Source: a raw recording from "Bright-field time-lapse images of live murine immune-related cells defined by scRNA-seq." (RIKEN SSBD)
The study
Single live mouse cells were filmed in bright field, then isolated by an automated cell picker and profiled by single-cell RNA sequencing, which gave each cell its type. One set covers three cell lines (T cell, leukemia, hematopoietic progenitor), the other primary blood cells (CD4+ T, CD8+ T and B cells).

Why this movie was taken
It is one of many recordings collected to pair the live appearance of a cell with its sequenced type; it was not chosen for an event. This cell was assigned to the leukemia line; the three lines were imaged as a mixture (inferred from the file name). Greyscale transmitted light, Nikon Ti2-E, 20x objective, one focal plane, no reporter: brightness is optical contrast and depends on focus. 30 frames, 1 min apart, 0 to 29 min; none dropped or averaged. The field is a 32 x 32 µm crop, enlarged 4x to 0.08 µm per pixel, so fine detail is limited. The crop appears to be re-centred on the cell in each frame (inferred), so travel cannot be measured. Other cells in view are of unknown type. No treatment is recorded; medium, temperature and substrate are unknown.

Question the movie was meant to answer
What do the outline, size and internal texture of this cell look like over 29 minutes, and do they change?

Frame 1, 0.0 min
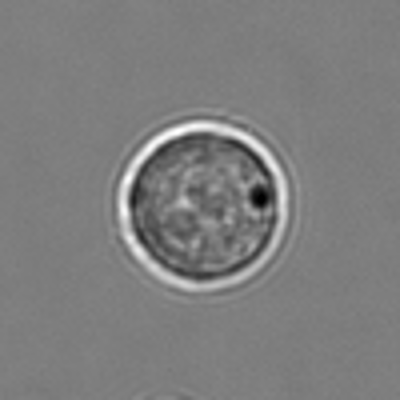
The subject is a single mouse leukemia-line cell, a blood-derived cell that has lost normal control of proliferation. Lines like this usually grow in suspension. Without firm adhesion, cortical actomyosin tension under the plasma membrane, balanced by internal pressure, pulls the cell toward a sphere. A large nucleus typically fills much of the interior, leaving a thin shell of cytoplasm for mitochondria, vesicles and lipid stores. The recording asks whether this form and texture hold over 29 minutes, so that the cell's appearance can be paired with its transcriptome.

At the start the cell is rounded and apparently unpolarised: its outline is smooth and nearly circular, about 12 to 13 µm across, with no blebs, ruffles or uropod. The sharp, unbroken edge suggests an intact membrane, though no viability dye confirms that. Its interior is finely mottled, probably organelles overlying chromatin, and no nuclear border can be traced, so the cell-cycle stage stays open; roundness alone does not indicate mitosis in a suspended cell.

One compact body, roughly 1.5 µm wide, lies just inside the cortex. Its strong contrast implies a refractive index unlike the surrounding cytoplasm, probably a lipid droplet, with a vacuole or dense lysosome as alternatives.

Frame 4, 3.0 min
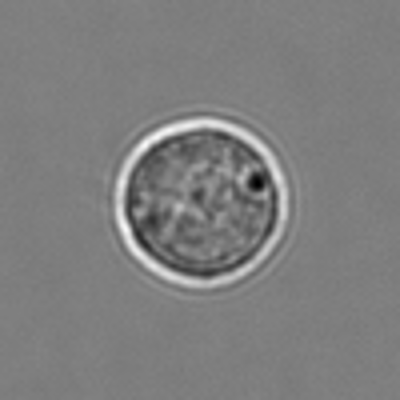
The leukemia cell keeps its tensioned, rounded form while its contents turn slightly, probably because the whole cell does. The compact body stays just under the cortex, hardly moving around it in the first minute, then travelling roughly 1 µm along it over the next two. The mottled interior turns in the same sense, by roughly 9 degrees between 2 and 3 min, and a denser patch near the opposite margin goes with it. A loosely attached cell rolling or pivoting by some 10 to 20 degrees would carry all of these together. Cytoskeletal transport or local stirring of cytoplasm could instead move each separately, and the unequal shifts leave room for some of that.

The finer mottling also rearranges from minute to minute, as expected from jostling organelles, though slight tilt or focus change would alter it too. A faint streak stands just outside the margin opposite the body at 2 to 3 min; it may be a fine surface process, but it is too weak to tell from debris. The cell neither measurably swells nor shrinks, and no bleb forms, so nothing here suggests polarisation, volume loss or entry into division.

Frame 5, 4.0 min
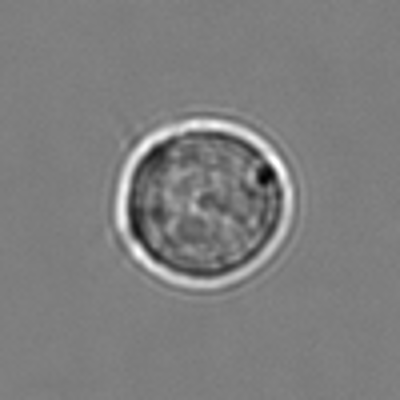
The leukemia cell's smooth cortex now deforms slightly, and the compact body comes to lie against it. The outline becomes a little uneven, with a flatter flank opposite the body and shallow corners on either side of that flank. Small local differences in actomyosin tension or membrane attachment could do this, and so could a weak contact with the substrate. Two faint streaks stand outside this flank, one near each corner, on the same side as the weak streak at 2 to 3 min. Fine protrusions anchored there would fit, but debris is not excluded. With diameter almost unchanged, volume is probably steady.

The body moves about 0.8 µm, mostly outward, until it abuts the cell edge. The interior opposite, with its denser patch, turns a few degrees in the other rotational sense. This weakens the earlier suggestion of whole-cell turning within the image plane; out-of-plane rolling or separate organelle movement now fits better. Rolling would also explain the reshuffled mottling. Nothing shows the body fusing with the membrane or leaving the cell.

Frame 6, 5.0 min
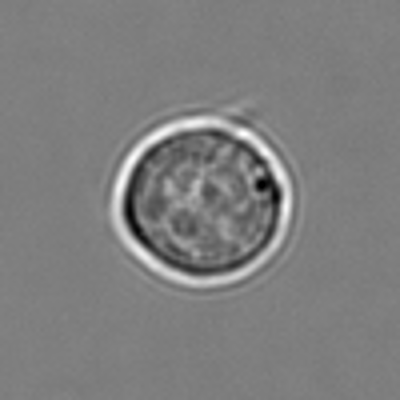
The leukemia cell begins to lengthen as its cortex is reshaped within a minute. The corner on the upper flank at 4 min has rounded off, the margin opposite the compact body now comes to a blunt point, and the flank beside the body has straightened. The cell is about 7% longer than wide. Uneven actomyosin tension or a weak pull at an attachment could do this at nearly constant volume, as the steady diameter suggests, though rolling could also bring different contours into view. A fine streak again projects just outside the cell, now on the shoulder above the compact body. This makes a short-lived, thin membrane process somewhat more plausible, but drifting debris remains possible.

The compact body moves roughly 0.7 µm along and slightly inward from the membrane, so its contact was not a step toward visible release. The dense patches in the interior, possibly nucleoli or condensed chromatin, turn about 6 degrees the same way, so a small turn of the whole cell probably accounts for much of that shift. A second dense spot now lies against the adjacent cortex. It may be a neighbouring granule previously overlapped or out of focus, or cortex at the corner; splitting of the body cannot be established.

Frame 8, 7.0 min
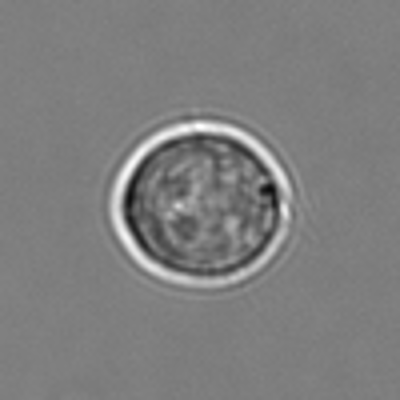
The leukemia cell reaches its most elongated form, while fine structures touch its surface at opposite ends. At 6 to 7 min the cell is about 9% longer than wide, first with a blunt point on the side away from the compact body and then with a corner beside the body as well. Uneven cortical tension could draw it out this way, as could weak attachments pulling at the ends; projected area stays nearly constant, so neither swelling nor collapse is needed.

At 6 min a fine structure disturbs the rim at the shoulder above the body, and a separate thin fibre stands outside the opposite, pointed end. At 7 min fainter streaks lie outside the membrane beside the body. Two structures on opposite sides at once cannot be one short process sweeping round, so several microvillus-like or filopodial processes fit better. Retraction fibres holding the ends are possible; in other cells, rounding after partial loss of adhesion leaves such fibres behind [PMC10165398]. Loosely held particles are not excluded.

The compact body shifts only about 0.4 µm or less each minute and abuts the cortex at 7 min. A broad dense patch across the cell, possibly a nucleolus or condensed chromatin, keeps its place, arguing against a large whole-cell roll. Brighter granular spots between them rearrange, as small organelles or focus changes could do.

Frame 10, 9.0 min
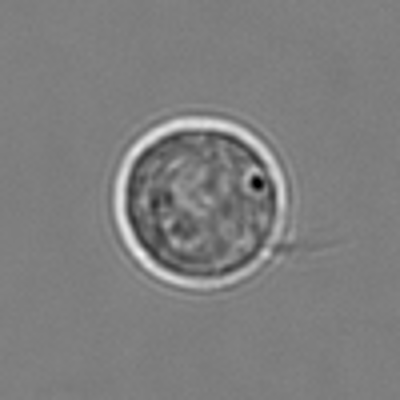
The leukemia cell now appears to carry a long, thin surface process, while its cortex pulls the body back toward a circle. At 9 min a slightly curved fibre reaches some 5 to 7 µm outward from a disturbed spot on the membrane. Faint, blurred fibres already stand near this site and beside the compact body at 8 min, so the clear fibre at 9 min probably swung or drifted into focus and need not have grown within the minute. Its length makes a filopodium or membrane tether likelier than a short microvillus, though an adhering fibre of debris remains possible. Its base lies about 3 µm from the bright rim spot of 7 min while the interior largely holds its layout, arguing against whole-cell turning.

The elongated, pointed outline at 7 min rounds up by 8 to 9 min with little change in projected area, as evenly distributed cortical tension would produce. The compact body separates from the cortical spot at 8 min, when its contrast is weak. It sits roughly 0.6 µm from its 7 min position at 9 min, sharply defined, ringed by a bright surround and still intracellular. The neighbouring spot is no longer distinct, and its fate cannot be resolved.

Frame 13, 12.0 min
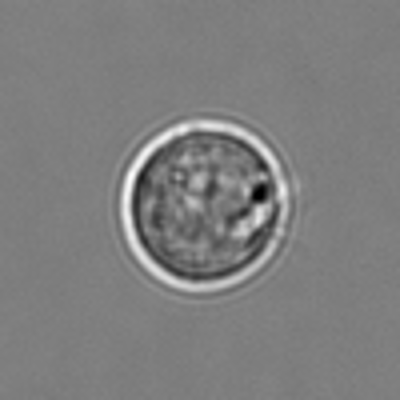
The leukemia cell shows several fine surface processes, and a new strongly contrasting region forms beside the compact body. At 10 min a few thin fibres fan out from one disturbed membrane spot. At 11 min one or two lie at the shoulder above the body, with a fainter one near the top of the cell; by 12 min only a small bright spot and faint traces remain outside the rim. The interior and the body turn a few degrees one way from 10 to 11 min, while the visible fibres shift the other way along the surface. Several filopodia, microvilli or membrane tethers moving in and out of focus therefore fit better than one process fixed to a turning cell, or a lone debris fibre.

A small bright spot near the body at 11 min precedes a patch about 4 µm long at 12 min, bordered by dense bands. It could be a fluid-filled vacuole, perhaps a macropinosome, or a ruffle or membrane fold over the cell; one focal plane cannot separate these. The body shifts by 0.5 to 0.7 µm per minute but ends near its 9 min place, and dense material persists across the cell, arguing against a large roll. The outline, most angular at 10 min, rounds up again by 12 min at nearly constant diameter, so the cortex still holds its tension.

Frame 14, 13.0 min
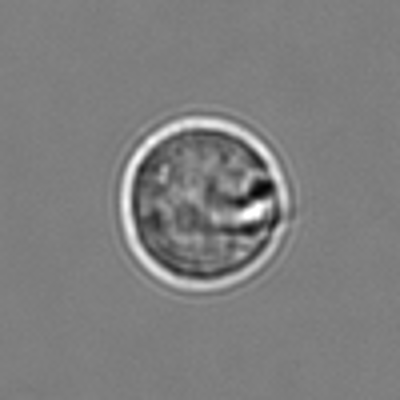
The leukemia cell's new surface or internal structure grows more pronounced within a minute, and now reads better as a fold or furrow than as a rounded vacuole. The patch lengthens from about 4 to 5 µm, its contrast strengthens, and it swings from oblique to nearly radial, with dense bands along both sides. Its outer end lies by a small notch in the cell edge, where the flank has also flattened. Local actomyosin contraction could crease the membrane this way, but a ruffle or thick process lying across the cell would look similar, and an elongated vacuole is not excluded. A one-sided structure in a cell still round elsewhere gives no support for cytokinesis.

The compact body now merges optically with the upper band and reaches the cortex, so its own shape and position are uncertain; fusion is not shown. A dense patch on the opposite side keeps its place, but the fine mottling as a whole matches the previous minute poorly, so a small tilt or focus shift may accompany the local change. Overall diameter holds, without visible swelling or collapse.

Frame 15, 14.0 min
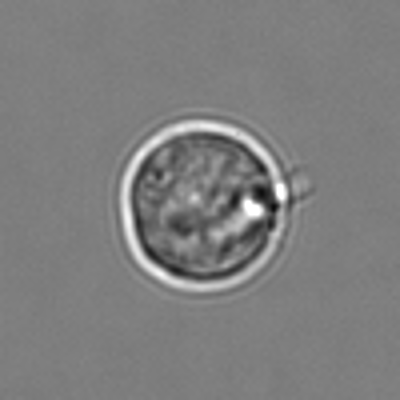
The leukemia cell's disturbed surface site now spans the membrane edge, linking the internal-looking fold to the outer processes described earlier. Two faint fibres project about 2 µm beyond the rim, beside an intense spot on it, while the elongated patch just inside swings from nearly radial to oblique. The patch stays about 5 µm long and broadens, and its outer part becomes a strongly refracting spot. This shared location favours a ruffle, or a tuft of filopodia or tethers lying partly over the cell, above an enclosed vacuole. A cortical crease with processes at its mouth remains possible. Actin turnover could remodel such a structure within a minute, though tilt or refocusing could also sharpen it.

The notch seen at 13 min is no longer distinct and the flank rounds out at nearly constant diameter, which weakens a sustained contractile furrow. A dense spot stays under the cortex, probably the original compact body. Across the cell, dense patches and granules rearrange, so some rolling or focus shift cannot be excluded. Neither membrane rupture nor expulsion of material is shown.

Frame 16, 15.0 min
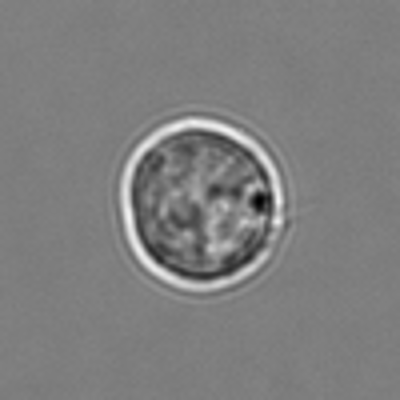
The leukemia cell loses the most intense part of the fold-like structure within a minute, while a compact body and a smaller surface disturbance remain. The bright spot and the sharp dense bands that built up to 14 min are gone, with no lasting notch or visible swelling, but a weaker pale, granular area about 4 µm long stays inward of the body. The fading of the surface part fits a ruffle or tuft of processes that lay over the cell and then retracted or swung away. A vacuole that emptied, or any structure that left the focal plane, would look similar, and the pale remnant keeps an internal component open. The dense body, about 1.4 µm across, sits sharply just inside the cortex near its earlier location. If it is the original, its merging at 13 min was optical overlap, not fusion.

A weaker rim spot now lies roughly 2 µm farther along the membrane, with a faint fibre outside it, so some surface process probably persists. The outline becomes slightly angular, about 7% longer than wide, at near-constant diameter. The mottling across the cell has changed too much since 14 min to show whether the cell also tilted.

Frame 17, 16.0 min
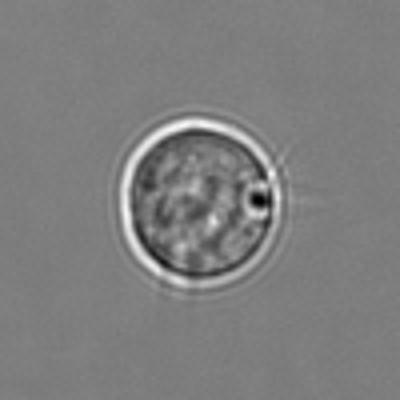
The leukemia cell regains an almost circular outline while fine processes remain active at its surface. The angular flanks of 15 min smooth out with only a very slight decrease in width, as evenly distributed cortical tension would produce, and no bleb remains. Faint fibres now fan out from the membrane near the compact body, one oblique and others reaching roughly 3 µm outward, and short streaks break the rim at a second site at the bottom of the cell. The rim spot lies on the other side of the body, nearly 4 µm from its 15 min position. Since the body itself barely moves, these processes probably shift, or come in and out of focus, independently of it; in-plane turning of the whole cell cannot explain this.

The compact body regains the bright surround it showed at 9 to 10 min, now brighter, almost closed and about 3 µm across. A refractile lipid droplet in slightly different focus would produce such a ring, though a granule inside a fluid-filled vacuole is possible. The central mottling rearranges considerably, so organelle movement, a small tilt or refocusing could all contribute.

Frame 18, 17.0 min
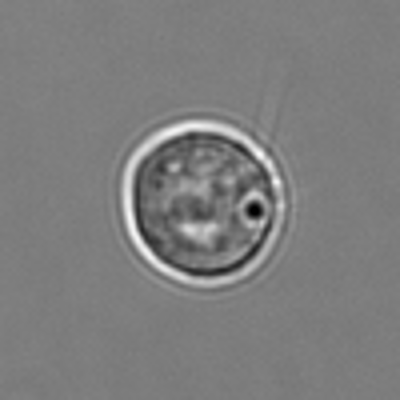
The leukemia cell's fine processes reach farther into view, while the compact body separates from the cortex. Two faint, nearly parallel lines now extend at least 6 µm outward from the shoulder above the body, and several small bright spots stud the nearby rim. These could be bases of filopodia or membrane tethers seen end-on or in overlap. The 16 min fibres pointed in other directions, so sweeping or refocusing is likelier than fresh growth; the pair might also be two edges of one defocused fibre.

The body shifts about 1 µm, partly inward, and its surround forms an even ring that travels with it. This favours a spherical, refractile inclusion such as a lipid droplet over a granule loose in a vacuole, without excluding the latter. The interior may turn about 10 degrees in the same sense as the body, but its match to the previous minute is weak. A bright patch about 3 µm wide appears below a dense central region, so organelles may have rearranged or the cell tilted. The opposite flank flattens slightly, and the projected diameter falls by about 1.5% to its smallest value so far, a change small enough for focus or tilt to explain.

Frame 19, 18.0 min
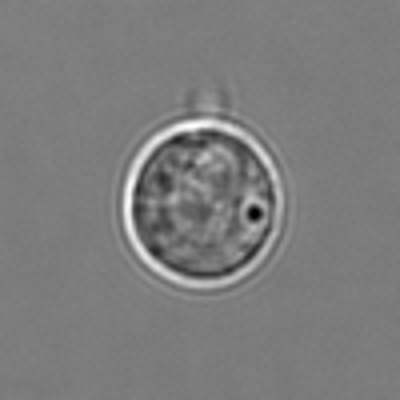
The leukemia cell's surface process now lies at a different part of the membrane, while the cortex smooths the flattened flank. The parallel lines and rim spots above the compact body are gone. A blurred, open-ended structure, about 2.5 to 3 µm wide and 2 to 3 µm long, stands at the top of the cell, some 5 µm along the surface. Its paired edges resemble those at 17 min, which favours one flexible tether or tuft swinging round out of focus, though a separate process is possible; filopodia of infected dendritic cells do pivot at their base [PMC3369929]. A bleb is unlikely, because no closed, rounded cap is visible.

The compact body shifts only about 0.3 µm and keeps its ring, so in-plane turning of the whole cell cannot carry the process that far. The bright patch below the central dense region disappears within this minute, so it was no lasting compartment; organelle shuffling or a small focus change could explain it. The outline loses its flat stretch but stays about 5% longer than wide, without visible swelling.

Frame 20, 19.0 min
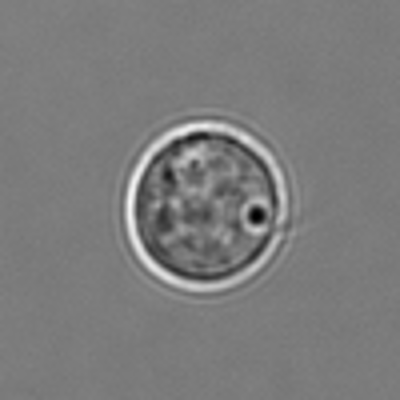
The leukemia cell's surface activity again changes site within a minute while its interior largely holds its arrangement. The open-ended structure at the top is gone, leaving a smooth edge, and a faint fibre now projects roughly 3 µm from a small break in the rim contrast just below the compact body. These sites lie about 11 µm apart along the membrane, so separate filopodia or tethers moving in and out of focus explain the change better than one short process sweeping round. This weakens the single swinging process favoured at 18 min, although a long, flexible fibre remains possible.

The compact body moves barely 0.2 µm relative to the cell and keeps its even ring, consistent with a lipid droplet. Central dense material also stays put, while two dense patches opposite the body shift about 0.5 to 0.8 µm, suggesting local organelle movement or slight tilt rather than in-plane turning. The shoulder above the body flattens slightly at near-constant diameter, and the rim break comes with no visible collapse or leakage.

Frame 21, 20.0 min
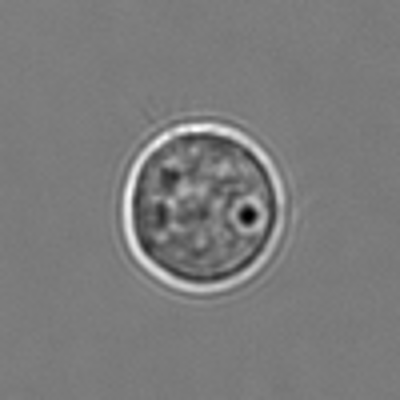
The leukemia cell again shows fine surface processes at two well-separated sites at once, while its rim becomes nearly continuous where it was broken at 19 min. Two short, faint fibres stand just outside the upper shoulder opposite the compact body, near a slightly flattened, beaded stretch of rim. A fainter trace remains outside the membrane beside the body. Like the paired sites at 6, 11 and 16 min, this favours several filopodia or tethers, moving in and out of focus, over one process circling the cell. The restored rim also suggests that the earlier break was optical overlap by a process rather than a lesion.

The compact body shifts about 0.5 µm inward, its ring intact and now clear of the cortex, so it is not firmly anchored there. Central dense material barely moves, and the two patches opposite shift only about 0.3 to 0.5 µm, in different directions. Local cytoplasmic movement therefore fits better than a large roll, though slight tilt is possible. Diameter holds, with no sign of swelling.

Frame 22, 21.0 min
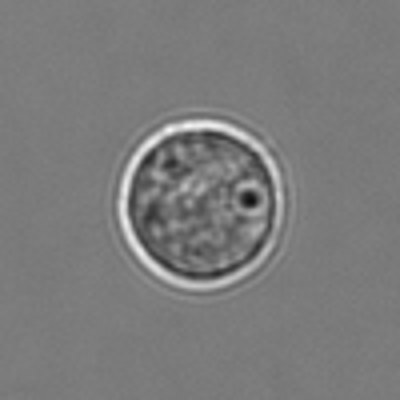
The leukemia cell's fine processes drop out of view while its contents rearrange without turning as one body. The fibres at both sites are no longer clear; only a slight bright corner on the rim, within about 2 µm of the upper site, may mark where one attaches. Retraction or movement out of focus would look the same.

The compact body travels about 1 µm, mainly along the cortex and slightly toward it, with its ring intact. This is faster than in the preceding minutes and fits an inclusion that is free to drift or be transported. Of the two opposite patches, the upper moves about 0.8 µm the other way round, so whole-cell turning in the image plane cannot explain both. All three lie slightly nearer the edge, while the patches fade and the central dense region breaks into finer mottling; a small tilt, or a focus shift sampling another level, probably contributes. The cell becomes slightly rounder at nearly unchanged diameter, so cortical tension and volume appear maintained.

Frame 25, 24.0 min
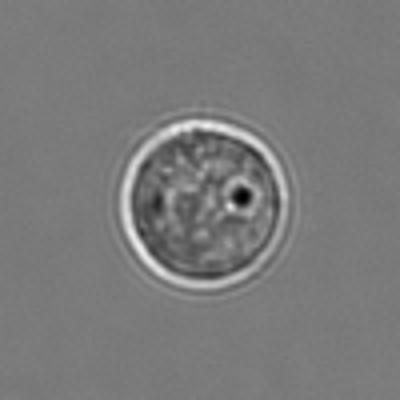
The leukemia cell keeps its tensioned, near-circular form while the compact body moves deeper into the cytoplasm and surface processes come faintly into view. The body backtracks rather than travelling steadily: it shifts about 0.7 µm by 22 min, partly along the cortex and partly inward, moves little in the next minute, then largely reverses its movement along the cortex by 24 min, ending nearly 1 µm farther inside. That suits an untethered inclusion in moving cytoplasm better than sustained directed transport.

In the last minute, the body and the dense patch across the cell both move toward the top of the cell by roughly 0.6 to 0.8 µm. In-plane turning would send them opposite ways, so a small out-of-plane roll fits best, and would also reshuffle the mottling. A ring-like feature near the top lasts only for the 23 min frame. A bright spot now breaks the body's even surround, perhaps a neighbouring granule.

Very faint streaks lie outside the membrane at 22 min and clearer ones outside the top at 23 min, and the rim there is beaded at 24 min, consistent with attached processes. Diameter holds, with no sign of swelling.

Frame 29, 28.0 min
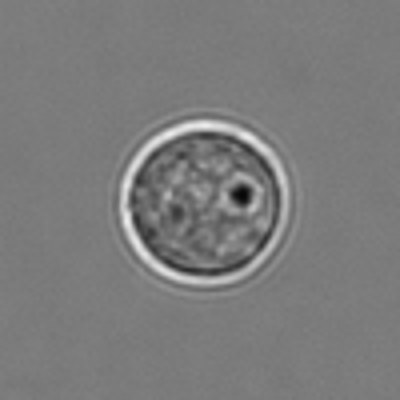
The leukemia cell holds its round, tensioned form while its organelles move independently of one another. The compact body stays within about 0.4 µm of its place each minute and ends almost where it began. The dense patch opposite drifts inward by only about 0.3 µm a minute until 26 min, then jumps inward by about 1.2 µm by 27 min, finishing roughly 1.7 µm from where it started if it is one structure. Such unequal, stepwise movement fits local stirring or intermittent transport better than continued rolling of the whole cell. It also weakens the earlier reading of this patch as a nucleolus or condensed chromatin, unless the nucleus itself turns. A second dense spot beside it at 26 min leaves its identity uncertain.

The bright spot beside the body fades and its surround is nearly even again by 28 min, as expected if a neighbouring granule separated or defocused. The beaded upper rim smooths at 25 min, is disturbed again at 26 min, and is smooth by 28 min, consistent with intermittently visible processes. By then a small kink marks the flank opposite the body, and the cell is about 5% longer than wide. Diameter holds without blebbing, so volume and cortical integrity appear maintained.

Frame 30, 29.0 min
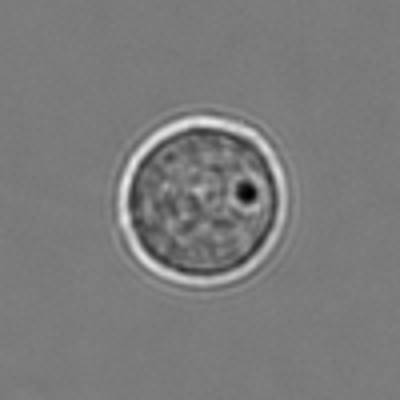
The leukemia cell's cortex keeps shifting its shallow irregularities, while its contents rearrange without a change in cell size. The small kink opposite the compact body at 28 min gives way to a shallow corner at the shoulder above the body, with flatter stretches along the upper flanks and a slight step low on the opposite flank. Overall roundness is unchanged, the cell being about 4 to 5% longer than wide in both frames. Local differences in actomyosin tension could produce this, and similar corners have rounded off within minutes before. No fibre is clear outside the membrane, so an attached process need not be involved.

The compact body shifts about 0.6 µm toward the cortex but stays inside, compact and ringed, still most consistent with a lipid droplet. The dense patch opposite breaks into finer mottling; organelle dispersal or a small tilt or focus shift would look alike, and its loss further weakens the nucleolus reading.

Over 29 minutes, this cell therefore keeps its size and overall roundness, while its surface and internal texture change from minute to minute. It shows no sustained polarisation, blebbing or division, and the body's persistence is its steadiest internal feature.

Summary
This leukemia-line cell behaves as a loosely attached or suspended cell in which cortical actomyosin tension, balanced by internal pressure, probably maintains a near-sphere. It stays about 12 µm across from 0 to 29 min. It is most elongated at 6 to 7 min, about 9% longer than wide with blunt points, and rounds up by 9 min. Smaller corners and flattened flanks form at 10, 15, 17 and 29 min, and the earlier ones smooth out within a minute or two, as expected if tension varies locally and then evens out.

Fine fibres appear intermittently outside the membrane until 23 min, most clearly at 9 min and at two separate sites at once at 4, 6, 11, 16 and 20 min. They are probably filopodia, retraction fibres or membrane tethers moving through focus. None is clear after 23 min; whether they retract or leave the focal plane is unknown. A fold-like structure is strong from 12 to 14 min and has lost its brightest part by 15 min, leaving a weaker pale area, which fits a ruffle or tuft of processes somewhat better than a lasting vacuole.

Inside, mottled organelles and perhaps chromatin rearrange: the texture resembles itself from one minute to the next but not across 12 to 20 minutes. Small turns of the contents, of about 5 to 10 degrees, go back and forth. One compact, refractile body, probably a lipid droplet, persists on the same side. Its centre lies about 1 µm from the cell edge for most of the first 16 min, and 2 to 3 µm inside it from 20 min on. Organelle movement, small tilts and focus shifts probably all contribute.

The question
The movie answers it partly. The outline is clear: the cell is nearly circular for most of the recording, with brief elongation at 5 to 7 and 15 min, and shows no sustained polarisation, blebbing or division. Projected width varies by only about 5%, largest at 4 to 6 min and smallest at 17 min, then recovering; focus could account for much of that, and volume is not measured directly.

Internal texture does change. Dense patches visible at 9 and 20 min give way to finer mottling by 29 min, while the compact body persists. A single focal plane cannot separate organelle rearrangement from tilt or refocusing, and no nuclear border can be traced.

This quiet, round form does not typify the line. Of three other leukemia-line cells filmed in the same study, two elongate strongly and ruffle, and the third forms repeated processes. A T-line cell in the set is nearly as round as this one and also carries a compact dense body. Neither roundness nor the body is therefore likely to identify the leukemia line by itself, although so few cells cannot settle it.

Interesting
1. Fine fibres project from several membrane sites (for example 6, 9, 16 and 20 min). They could be filopodia, tethers or retraction fibres that probe or hold the substrate; HeLa cells rounding after partial loss of adhesion leave retraction fibres behind [PMC10165398]. I am moderately confident that they belong to the cell, because they disturb the rim and because other cells of this line form processes, but less so about their type. Faster imaging with membrane and actin labels, with and without an actin inhibitor, would test this.

2. One refractile body persists for 29 min and moves from the cortex to 2 to 3 µm inside the edge. It could be a lipid store, dense lysosome or other inclusion; lipid droplets have been identified in living cells by their distinct refractive index [PMC6922317]. Its persistence is fairly certain; its identity is not. Neutral-lipid and lysosomal dyes would identify it, and tracking with microtubules disrupted would test for transport. Comparing many sequenced cells could show whether it accompanies lipid-metabolism genes.

3. The fold-like structure appears and largely disappears between 11 and 15 min. It could be a ruffle, perhaps linked to macropinocytosis, but uptake was not seen and my confidence is low. Optical sectioning with a membrane dye and fluorescent dextran would separate ruffle, crease and vacuole.

